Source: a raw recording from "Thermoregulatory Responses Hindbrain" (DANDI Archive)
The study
The authors image the hindbrain of larval zebrafish by two-photon microscopy, one plane after another, while a heating laser delivers a slow, random temperature stimulus and the tail is tracked. They ask how hindbrain activity relates to temperature and thermoregulatory behaviour.

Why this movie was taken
It is one recording of many, not chosen for its content: Fish07, 5 days post fertilisation, mitfa -/- (pigment-deficient), ventral hindbrain, plane 13 of 30. The single grey panel shows elavl3-H2B:GCaMP6s in neuronal nuclei (round spots, brighter as calcium rises); the vglut2a-mCherry channel is not shown. Whole recording, 0-493.3 s, 197 frames about 2.5 s apart, each averaging 6 raw frames, so fast changes are blurred. Pixels are 1 µm; light smoothing, fixed contrast, gamma 0.8; no motion or bleaching correction added; orientation may be rotated or mirrored. Warming fluctuates throughout: 22.1 °C at 0 s, 24.4 at 20 s, then about 24.3-26.7 °C in the 10 s samples. Tail movements (outside the image; small ones may be missed): 0-22, 48-54, 58, 94-98, 115-145, 216-222, 228-230, 291, 297-305, 326-337, 340-342, 368-372, 432-438, 442, 451-465, 472-479 s.

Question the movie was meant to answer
Does the brightness of hindbrain nuclei change over the recording, where, and is any change related to temperature or tail movements?

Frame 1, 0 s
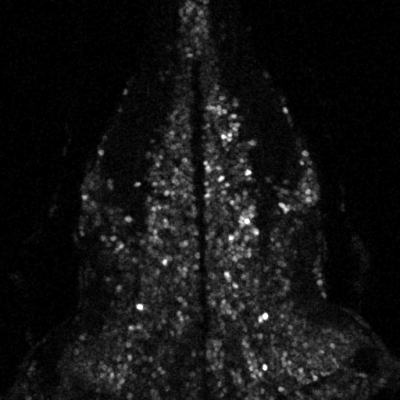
The hindbrain of this larva turns sensory input, including skin temperature relayed by trigeminal and other sensory neurons, into commands for swimming and turning. Its neurons lie in paired columns on either side of the midline, with largely nucleus-free regions alongside that are probably neuropil and fibre tracts. The tissue narrows at one end, probably toward the spinal cord, and broadens at the other, probably the rostral side. Nuclear GCaMP6s brightens when spiking lets calcium enter the cell and reach the nucleus. It rises and decays over seconds, so it reports recent bursts rather than single spikes. Fluctuating heat will test which neurons follow temperature, which follow swimming, and which do neither.

At this moment the fish is at its coolest sampled temperature, 22.1 °C, and the tail is moving. Most nuclei are dim, while scattered ones are very bright. One half of the medial hindbrain holds more of these, including a cluster near the narrow end and another farther along the column; lateral groups also stand out. This could reflect activity on one side during a turn, but a tilted imaging plane or uneven indicator expression could look the same. A single frame cannot separate calcium from expression; nuclei that later dim will reveal which were active.

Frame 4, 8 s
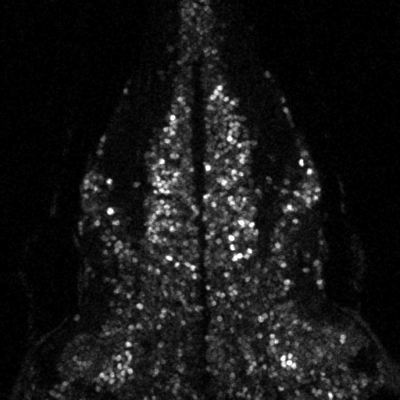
The hindbrain appears to enter a broadly active, two-sided state while the tail keeps moving and the fish is probably warming. Medial nuclei in the initially dimmer column brighten by 3-5 s, and the opposite column gains more bright nuclei; paired groups near the broad end also strengthen. Most of this is in place by 5 s and persists at 8 s, a pace compatible with the slow rise of nuclear GCaMP6s. Swim-command neurons, heat-driven neurons or arousal at the start of scanning and heating could all contribute, and this interval cannot separate them.

Part of the change is probably not calcium: at the narrow end and laterally, the pattern of nuclei itself changes, as if the tissue shifted slightly in depth. Two lateral nuclei that become bright could be newly active or newly in focus. The early one-sidedness therefore looks less like a turn signal, and, correcting the first note, dimming alone cannot prove that a nucleus had been active.

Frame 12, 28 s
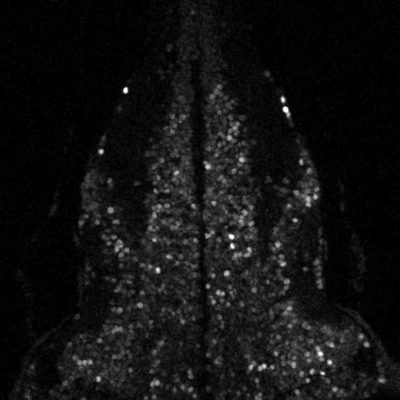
The medial hindbrain leaves its broadly active state as the bout of tail movement ends, while a small lateral population switches on. Both columns stay bright through 20 s, then dim at 25 s and further at 28 s. With movement stopping at 22 s, this is what swim-related neurons would show as their spiking stops and nuclear calcium clears over seconds. Many nuclei keep their positions as they fade, so calcium decay is likelier here than a depth shift. A few, including a pair in the more active column, stay bright.

Neurons along both outer margins near the narrow end do the opposite: faint in the same places at 8 s, they brighten at 25 s and are intense by 28 s. That argues against uniform loss of light. They may respond to warmth or to the end of swimming. Since the water has also warmed since the start, the medial dimming could instead reflect lost cool drive or waning arousal; later bouts will test this.

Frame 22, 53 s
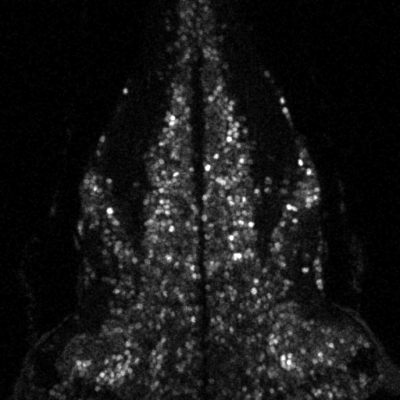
The medial hindbrain falls quiet while the fish rests, then re-enters a broadly active, two-sided state with the next tail movements (48-54 s). Through 45 s both columns keep dimming to a low, even level, including the pair that had outlasted its neighbours. By 53 s many medial nuclei on both sides are bright, lateral groups strengthen, and roughly mirror-image clusters appear near the broad end. This second match to movement comes in already warmed water, which favours swim-related or arousal activity over cool drive as the common factor, though a brief heat fluctuation could trigger both.

At 48 s the nuclei smear along the body axis, so swimming probably moves the brain. Several medial nuclei brighten where they stood at 28 s, as calcium would produce, but the newly distinct nuclei at the narrow end may partly reflect a change in depth.

The outer-margin neurons mostly weaken unevenly, some before movement resumes, so they neither simply track sustained warmth nor stay on throughout rest.

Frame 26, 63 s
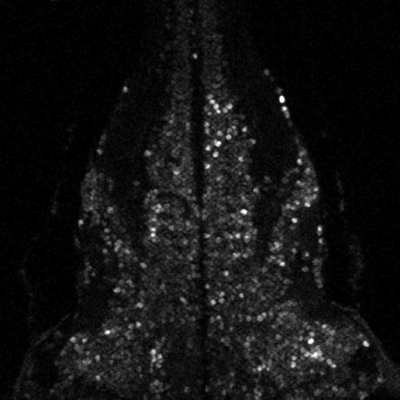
The hindbrain's two-sided active state lasts only briefly past the 48-54 s movements: both medial columns are still bright at 55 s, then fade by 63 s, further in the column that was dimmer at the start. The isolated movement at 58 s holds up the fall for one frame (58-60 s) but does not restore the broad state, as a weak or very brief command might do. Part of the drop is probably optical, because between 55 and 60 s distinct nuclei vanish at the narrow end and the pattern changes along the columns and near the broad end, as if swimming had displaced the brain in depth. The mirror-image clusters noted at 53 s are therefore weaker evidence of activation.

Once the view steadies at 60-63 s, further fading of many nuclei is better explained by calcium decay. A one-sided cluster toward the narrow end emerges by 58 s, is sharp by 60 s and stays bright at 63 s. It could be neurons with lateralised firing that starts around this small movement and persists, but a tilted plane could also expose it on one side. Some outer-margin neurons on that side brighten too, while the opposite margin weakens, arguing against a uniform warmth response.

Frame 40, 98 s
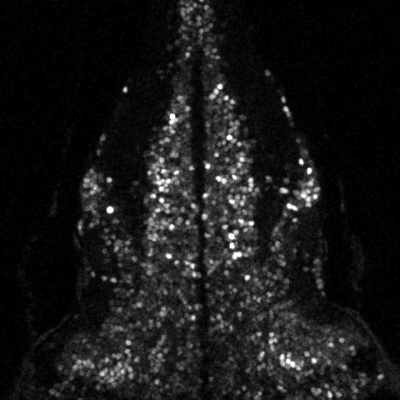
The hindbrain settles back into rest while the fish is still, then a third bout of tail movement (94-98 s) brings back the broad, two-sided active state. Both medial columns stay low through 93 s, even as the sampled temperature climbs from 24.4 to 26.5 °C between 80 and 90 s. Neither sustained warmth nor this sharp warming drives these neurons directly, although the warming could have helped prompt the bout that follows. Between 93 and 98 s nuclei brighten along both columns, in paired lateral groups and near the broad end. Swim-command or arousal activity is the likeliest common factor.

Distinct nuclei reappear toward the spinal cord as they did at 53 s. They build up over the same two frames as the columns, so they may be newly active as much as newly in focus. At least one faint lateral nucleus becomes intense almost in place, as calcium would produce.

The one-sided cluster at the narrow end fades largely in place by 76 s, so its activity after movement was prolonged but not lasting. Outer-margin neurons on that side stay bright through rest, then weaken with movement: perhaps rest-active or movement-suppressed, unless they moved out of focus.

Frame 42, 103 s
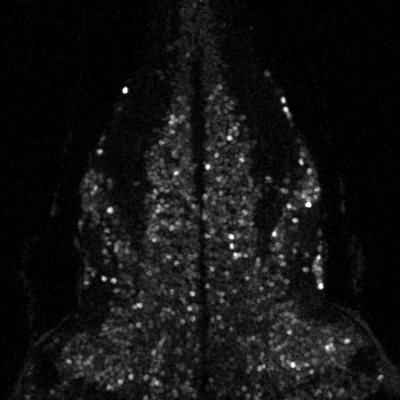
The hindbrain leaves its active state again as the 94-98 s bout ends. Nuclei in both medial columns are already dimmer at 101 s and mostly low by 103 s, having lost about three quarters of their rise in 5 s, and the paired lateral groups and the clusters near the broad end also fade. Many medial nuclei dim in place, so calcium decay after swim-related or arousal firing probably explains much of this third drop. The distinct nuclei toward the spinal cord fade in steps alongside them, so falling calcium can account for much of their loss too, unlike the abrupt change of pattern around 58 s; a small depth change cannot be excluded.

The decline is not uniform. A short row in one medial column and a nucleus beside the midline stay bright, perhaps because they fire for longer or simply hold more indicator. Several outer-margin neurons brighten on both sides while the medial columns fade, including a group nearer the broad end. As at 28 s, this follows the end of swimming and fits rest-active or rebound firing, though warmth or refocusing could contribute.

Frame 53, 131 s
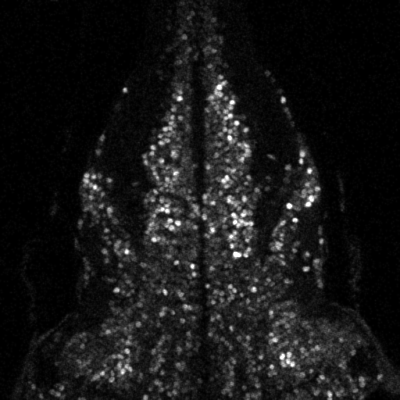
The hindbrain finishes settling while the fish rests, then rebuilds a broad active state and holds it during prolonged swimming (from 115 s). Both medial columns dim until 113 s, when nuclei smear along the body axis and a few brighten in one column, probably as movement begins. Activity spreads through both columns by 121 s and stays high to 131 s, mainly along their outer edges. It is no brighter overall than the short peak at 98 s, but it lasts: columns that had faded within 5 s of that bout now stay up for over ten seconds. Lateral groups and roughly paired clusters near the broad end brighten too. Many nuclei brighten in place after 121 s, so refocusing alone is unlikely; repeated swim-related bursts probably replace nuclear calcium as it clears, though rising heat or arousal could contribute.

Cells differ in timing. The short row that stayed bright at 103 s fades by 108 s and returns with swimming, while the nucleus beside the midline returns by 116 s but fades by 126 s, perhaps responding to onset. Both changes weaken the earlier high-indicator explanation. Several outer-margin neurons weaken again, as rest-active or movement-suppressed cells would.

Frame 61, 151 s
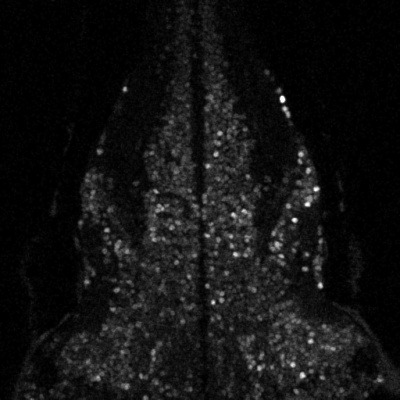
The medial hindbrain reaches its brightest state yet late in this long swim, then shuts down quickly once the tail stops at 145 s. Both columns jump to a peak at 141 s, about a quarter above their 131 s level, are still bright at 143 s, much dimmer by 148 s and nearly even by 151 s; the lateral groups and the paired clusters near the broad end fade too. A vigorous late burst adding to calcium already in the nuclei could produce the peak. The view at 143 s again closely matches that at 131 s, and many nuclei dim in place, so falling calcium after swim-related or arousal firing explains this fourth drop better than refocusing.

At 138 s the brain smears and shifts, probably through swimming, so the nuclei that briefly appear beside the columns may only have come into focus, and displacement may add to the peak. However, several nuclei near the midline in one column are bright at 143 s where they were dim at 131 s, and some outlast their neighbours, suggesting late-recruited or slowly decaying neurons.

Outer-margin neurons on one side intensify from 148 s, again as swimming ends. The opposite margin barely changes, so rest-active or rebound firing remains plausible but is not uniform, and warmth could still contribute.

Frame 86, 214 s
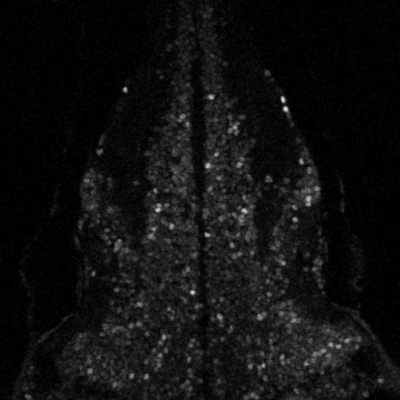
The medial hindbrain stays in its low state throughout about a minute of rest, leaving only sparse neurons active. Both columns remain dim although the water stays warm and fluctuates, so over this range heat alone does not trigger the broad state, which strengthens its link to swimming or arousal.

Individual neurons keep their own schedules. Several nuclei beside the midline are bright at 161 s but gone by 171 s, while one nearby is bright at 181 s, faint by 204 s and bright again at 214 s in the same place, as intermittent firing would produce. Another, near the narrow end, brightens by 161 s and stays visible, perhaps rest-active.

Clusters on one side near the broad end and along its outer margin strengthen at 181-194 s, then weaken; heat or spontaneous firing could drive them, but slight depth changes could too. Most outer-margin neurons on that side fade during rest, which favours post-swim rebound over steady rest activity; a pair nearer the narrow end persists.

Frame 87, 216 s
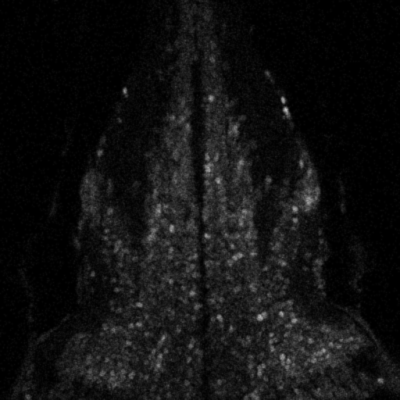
The hindbrain is at the very start of a new bout of tail movement (216 s), and its neurons have not yet entered the broad active state. Nuclei smear along the body axis, most clearly in the medial columns toward the narrow end, as they did at 113 s when swimming began, so the tail is probably tugging the brain. Both columns remain dim overall. Swim-related firing may have just begun, with too little time for calcium to build up in the nuclei.

A few cells stand out despite the blur: a nucleus near the midline, a short pair farther along the same column and a lateral nucleus on that side are brighter than at 214 s. They could be early-recruited neurons, but displacement could also have brought them into focus. Likewise, the dimming of several bright medial nuclei probably owes much to smearing. The persistent outer-margin pair stays bright, so any movement-related suppression has not yet appeared there.

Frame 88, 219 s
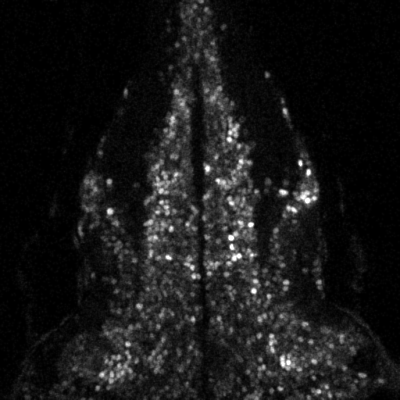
The hindbrain re-enters its broad, two-sided active state within one frame, while the tail is still moving (216-222 s). Nuclei brighten along both medial columns, again strongly toward their outer edges, as do lateral groups and roughly paired clusters near the broad end. This fifth match, after about a minute of rest in warm, fluctuating water, strengthens the link to swimming or arousal, though a rapid heat change remains possible.

Part of the jump is optical: the smear has cleared, and distinct nuclei reappear toward the spinal cord as at 53 and 98 s. Calcium probably rose too, since the midline nucleus, the short pair and the lateral nucleus that stood out at 216 s are brighter in nearly the same places, supporting early recruitment.

The outer margin splits: the persistent pair near the narrow end weakens, perhaps suppressed by movement or displaced, while neurons and a compact cluster nearer the broad end intensify, more on one side. Margin neurons are therefore not a single rest-active group.

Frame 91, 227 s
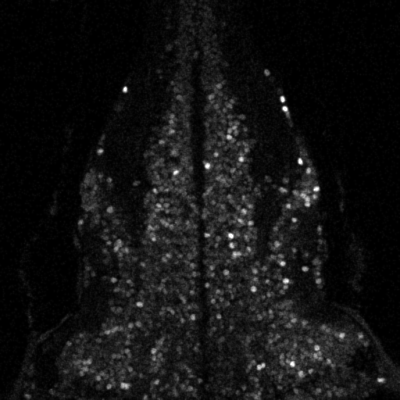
The medial hindbrain leaves its active state for the fifth time as the bout ends at 222 s. Both columns are still bright at 221 s, dimmer at 224 s and mostly low by 227 s. Many nuclei fade where they stood, so calcium clearing after swim-related or arousal firing probably explains most of this. Nuclei toward the spinal cord fade in steps over the same frames and the clusters near the broad end change pattern; a small return in depth may add to the calcium loss there.

Early recruitment does not predict how long a cell stays bright. The midline nucleus and the lateral nucleus that stood out at 216 s have faded by 227 s, while the short pair keeps about half of its rise. The longest-lasting cells are others: a different nucleus beside the midline, the one that outlasted the 94-98 s bout, stays intense, as do some of a row next to the short pair, suggesting prolonged firing or slower calcium clearance. A nucleus in the opposite column also stands out from 224 s.

At the outer margins near the narrow end, the weakened pair recovers and a neuron on the other side becomes intense, mostly between 224 and 227 s. This again fits release from movement suppression or rebound, though refocusing or warmth could contribute. The compact cluster nearer the broad end mostly dims, reinforcing the split among margin neurons.

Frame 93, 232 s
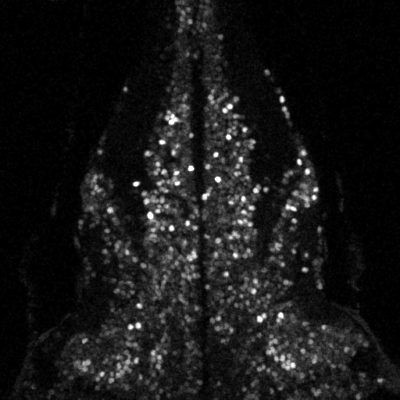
The hindbrain re-enters its two-sided active state with a brief new movement (228-230 s), only about six seconds after the last bout ended. Both medial columns are still mostly low at 227 s, partly recovered but blurred at 229 s, and bright by 232 s, just after the tail stops, as expected if nuclear calcium lags a short burst of firing. The movement at 58 s only held up a fade, so not every detected movement restores this state. Swim strength or arousal may matter, and a quick heat change remains possible.

The movement also changes the imaged depth: by 229 s the row of long-lasting cells has nearly vanished, the intense nucleus beside the midline has dimmed abruptly and other nuclei have appeared along the column edges, while the short pair is little changed. From 229 to 232 s, however, many medial nuclei brighten in place, so calcium probably rose too, although clearing blur sharpens them.

The intense outer-margin neuron fades by 229 s while the persistent pair weakens less. Such a fast loss seems too abrupt for calcium clearance, so displacement may explain some of the movement suppression proposed earlier.

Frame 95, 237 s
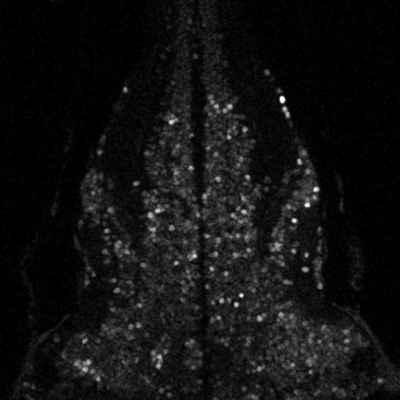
The medial hindbrain leaves its active state for the sixth time, as fast after this two-second movement (228-230 s) as after longer bouts. Nuclei in both columns are already dimmer at 234 s and mostly low by 237 s, as are paired lateral nuclei and many cells in the broad-end clusters. Most medial nuclei fade stepwise where they stood, to about half and then a fifth of their rise, including bright ones beside the midline, which points to calcium clearing after a short volley of swim-related or arousal firing. This supports a real calcium rise at 232 s. The distinct nuclei toward the spinal cord fade in the same stepwise way, so calcium probably explains much of their loss as well.

Other neurons escape the decline. One member of the persistent outer-margin pair stays intense, the other remains only moderately bright, and neighbours on that margin strengthen slightly, as do a few lateral nuclei on that side, fitting post-swim rebound. A small group beside the midline toward the broad end appears by 234 s and sharpens by 237 s. These cells could be activated after movement, driven by heat or newly in focus.

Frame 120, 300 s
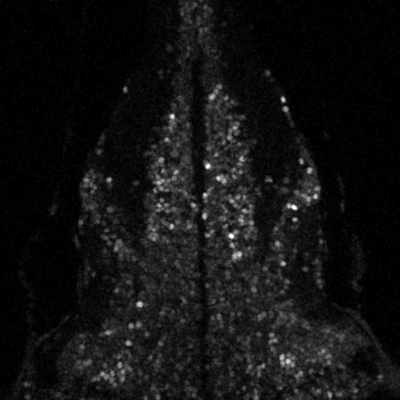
The hindbrain rests for about a minute, then returns to its two-sided active state as the tail moves (297-305 s). Both medial columns stay low through 297 s despite fluctuating warmth, including a fall of about 1 °C between samples at 260 and 270 s, again linking this state to swimming or arousal rather than heat alone. The brief movement at 291 s leaves the columns low, though a few one-sided cells toward the narrow end brighten from 287 s and peak at 292 s. By 300 s many nuclei in both columns are bright, mostly in the half toward the spinal cord, while medial tissue toward the broad end stays dim. Lateral cells and roughly paired broad-end clusters also brighten. Nuclei become distinct toward the spinal cord too, through activity, a depth shift or both.

Some neurons fire outside bouts. A nucleus beside the midline is bright by 279 s and still bright at 289 and 300 s in the same place, perhaps reflecting preparatory or spontaneous activity. The small group that appeared after the last movement fades by 257-267 s; one member brightens again by 289 s, suggesting intermittent firing. The outer-margin pair fluctuates but lasts through rest, then weakens with movement, so post-swim rebound alone does not explain it.

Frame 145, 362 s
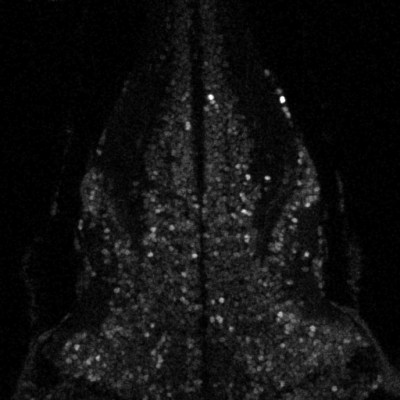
The hindbrain carries its 297-305 s activation to a peak, then goes through two more movement-tied rises. Both medial columns keep building after 300 s, with activity filling in toward the broad end, and peak at 305 s as the tail stops; they fall sharply by 310 s and are low through 325 s. By 332 s (swimming 326-337 s) they are bright again with lateral and broad-end groups joining, though somewhat below the 305 s peak. They dip at 340 s and recover partly at 342 s as a second movement ends, when different nuclei stand out, probably through both changing recruitment and displacement in depth. By 352 s, ten seconds into rest, most are low, consistent with calcium clearance after swim-related or arousal firing.

Sparse neurons run on other schedules. One beside the midline near the narrow end, visible at 320 s, is bright again at 352 s and more intense at 362 s, suggesting rest-period firing, though refocusing may help. A one-sided broad-end group brightens at 320 s without detected movement, perhaps spontaneously or with heat. The outer-margin pair weakens at 332 s and is brighter again by 352 s; the opposite margin's neuron, intense at 320 s, stays faint after the later bouts, so rebound is not consistent across cells.

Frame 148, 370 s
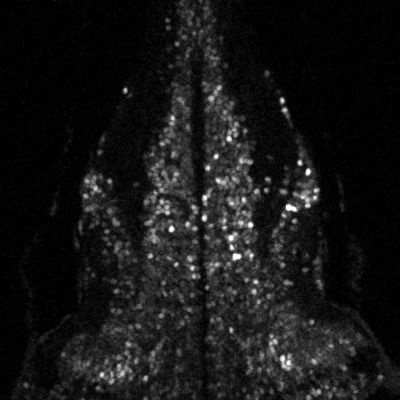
The medial hindbrain enters its two-sided active state again as the tail moves (368-372 s). Both columns are low at 365 s, and most nuclei are still dim in the 367 s frame, when the tissue smears. By 370 s many are bright, with lateral and broad-end groups joining, probably as calcium follows the onset of swim-related or arousal firing. A small group along one column's outer edge strengthens slightly from 365 s and becomes bright nearby, suggesting early recruitment. That column and its adjacent lateral group are brighter, perhaps reflecting turn bias, though a tilted plane could contribute. Nuclei toward the spinal cord brighten and sharpen together with the columns, so activity, clearing blur and a depth shift are hard to separate there.

The midline neuron that was intense at rest loses nearly half its brightness between 365 and 367 s; smearing by movement and falling calcium could both contribute. The opposite-margin neuron, faint at 362 s, is intense by 367 s, around movement onset; post-swim rebound cannot explain this, but spontaneous firing, heat or refocusing could. The persistent margin pair also weakens by 370 s, without disappearing.

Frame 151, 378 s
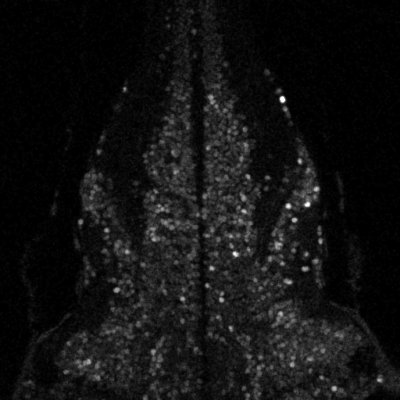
The medial hindbrain leaves its active state again as the 368-372 s bout ends. Both columns are still bright at 372 s, dimmer at 375 s and mostly low by 378 s. Many nuclei fade stepwise in place, so calcium clearance after swim-related or arousal firing probably explains most of the drop. Nuclei toward the spinal cord lose brightness in the same graded steps, so clearance can explain much of that loss too; the broad-end clusters change pattern by 375 s, where a small return in depth may add to it.

The column that was brighter at 370 s falls nearly level with the other, so uneven indicator expression alone cannot explain that asymmetry; turn-biased firing or a temporary shift in the imaged plane could. One cell of its outer-edge group still stands out at 378 s, suggesting prolonged firing or slow clearance.

Several lateral nuclei on that side emerge or strengthen from 372 s, and one of the persistent margin pair intensifies while its partner weakens, so even these neighbours do not act as a unit. The opposite-margin neuron dims by 372 s, again unlike post-swim rebound.

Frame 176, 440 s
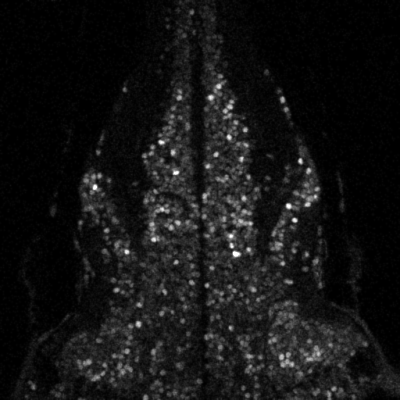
The medial hindbrain rests for about a minute after the 368-372 s bout, then re-enters its broad, two-sided active state with new swimming (432-438 s). Both columns stay low through 430 s despite fluctuating warmth, start to rise at 433 s and peak at 435-438 s. At 440 s, two seconds after the tail stops, they have begun to fade but many nuclei are still bright, especially toward the spinal cord and along the columns' outer edges, with lateral and broad-end groups joining. This again fits swim-related or arousal firing, with calcium outlasting the movement by seconds. New nuclei toward the broad end suggest a depth shift too. The outer-edge cell that stood out at 378 s dims by 388 s and is intense again in the same place, as repeated recruitment would produce. Its column is again somewhat brighter, from turn bias or plane tilt.

A neuron in the neuropil beside that column is intense at 388-408 s, then fades during rest; heat or spontaneous firing could drive it. The persistent margin pair weakens at 408 s, recovers by 420 s and weakens again by 430 s, before detected swimming, so movement suppression cannot explain all its dimming.

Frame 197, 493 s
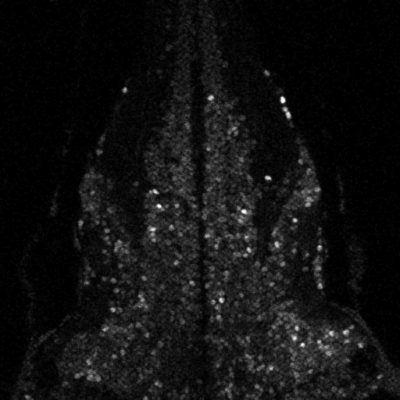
The medial hindbrain goes through two more swim-linked cycles, then ends the recording in its low state. Both columns keep fading through the brief movement at 442 s and are nearly at rest by 448 s, while the sampled temperature rises from 25.2 to 26.7 °C (440-450 s). They are strongly active at 458 s (swimming 451-465 s), partly faded by 468 s and bright again at 476 s (472-479 s). From 483 to 493 s many nuclei, including the intense outer-edge cell, fade step by step in place, as calcium clearance after swim-related or arousal firing would produce. A curved tissue boundary in one column stays traceable through this fade, fainter as the nuclei around it dim, so it gives no clear sign of a depth shift.

The neuropil neuron is intense again at 493 s, where it was faint at 448 s; delayed post-swim firing, heat or refocusing could explain it. One cell of the margin pair dims at 458 s but is bright at 476 s, further weakening consistent movement suppression, while its partner stays weaker. A one-sided broad-end group brightens as the columns quieten, so inactivity is not global. Overall, broad activation tracks movement better than warmth or warming; sparse cells' temperature responses remain unresolved.

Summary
The hindbrain turns sensory input into swim commands, and nuclear GCaMP6s reports its neurons' recent firing with a lag of seconds. Over the recording, the medial columns alternated between a low state and a broad, two-sided active state, often joined by lateral and broad-end groups. The active state appeared at 3-23 s, 53-55, 98, about 116-146 (brightest at 141), 219-224, 232, 302-307, 330-345, 370-373, 435-440, 456-466 and 476-481 s, during detected tail movements or within seconds of them. Once the tail stopped, nuclei typically kept 20-40% of their rise about 5 s after the peak and were near rest by 10 s, dimming in place, as expected when swim-related or arousal firing ends and calcium clears. Hindbrain turn neurons behave alike in other larvae, peaking about 2 s after a turn and decaying over 5-10 s (PMC4841782), and a medial hindbrain stripe is locked to swimming (PMC6134141). The columns stayed low through rests of about a minute (to 93, 214, 289 and 430 s) in warm, fluctuating water. Sparse midline, outer-margin, neuropil and broad-end neurons kept other schedules. Swimming also moved the brain: nuclei smeared at onsets, and the imaged depth clearly changed near the start and around 58, 229 and 340 s. Nuclei toward the spinal cord brightened and faded in steps with the columns, so much of their change is probably activity.

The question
This movie answers it largely for movement and partly for temperature. Nuclear brightness clearly changes: 59% of nuclei in the medial columns, and 38% across the field, follow a calcium-smoothed record of tail movement (correlation above 0.5; under 0.2% when that record is shifted in time). Compare 98 and 305 s (active) with 214 and 493 s (rest), or follow 216-227 s through one cycle. In two other larvae of the dataset, in similarly fluctuating warmth, field brightness also peaked just after detected movements and stayed near baseline otherwise. The link is imperfect, since the brief movements at 58, 291 and 442 s did not restore the broad state, and depth shifts inflate some contrasts. Sustained warmth does not produce it, and the sharpest sampled warming (24.4 to 26.5 °C, 80-90 s) left the resting columns low. No nucleus followed temperature beyond chance once movement was allowed for, but with a sample every 10 s weak or fast responses would be missed. The coolest view (0 s) coincides with swimming, so it cannot isolate cold.

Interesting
Temperature may act through swimming. Before the main bouts here the water had, on average, warmed by about 0.2 °C over 10 s, more than at shifted times (about 1 in 80 by chance); four other larvae lean the same way, clearly in only one. Warming might raise the chance of a bout, which then activates the columns. This was noticed afterwards in coarse samples, so confidence is low; repeated heat steps would test it.

Some neurons prefer rest. An outer-margin pair near the narrow end and a neuron in the neuropil (388-408, 493 s) are brighter in rest than around swimming, more than chance allows. The pair's two cells also differ (378, 476 s), so they are individuals. They may be rest-active or sensory cells, or partly displaced during swims; volumetric imaging with motion correction and cell-type labels would test it.

Early and long-lasting activity belong mostly to different cells. A midline nucleus, a lateral nucleus and a short pair stood out at 216 s, but by 227 s only the pair was still well above rest, while another midline nucleus was intense. Starting and prolonging swimming could involve separate neurons. Confidence is low because movement blurred 216 s; faster imaging, then ablation, would test it.

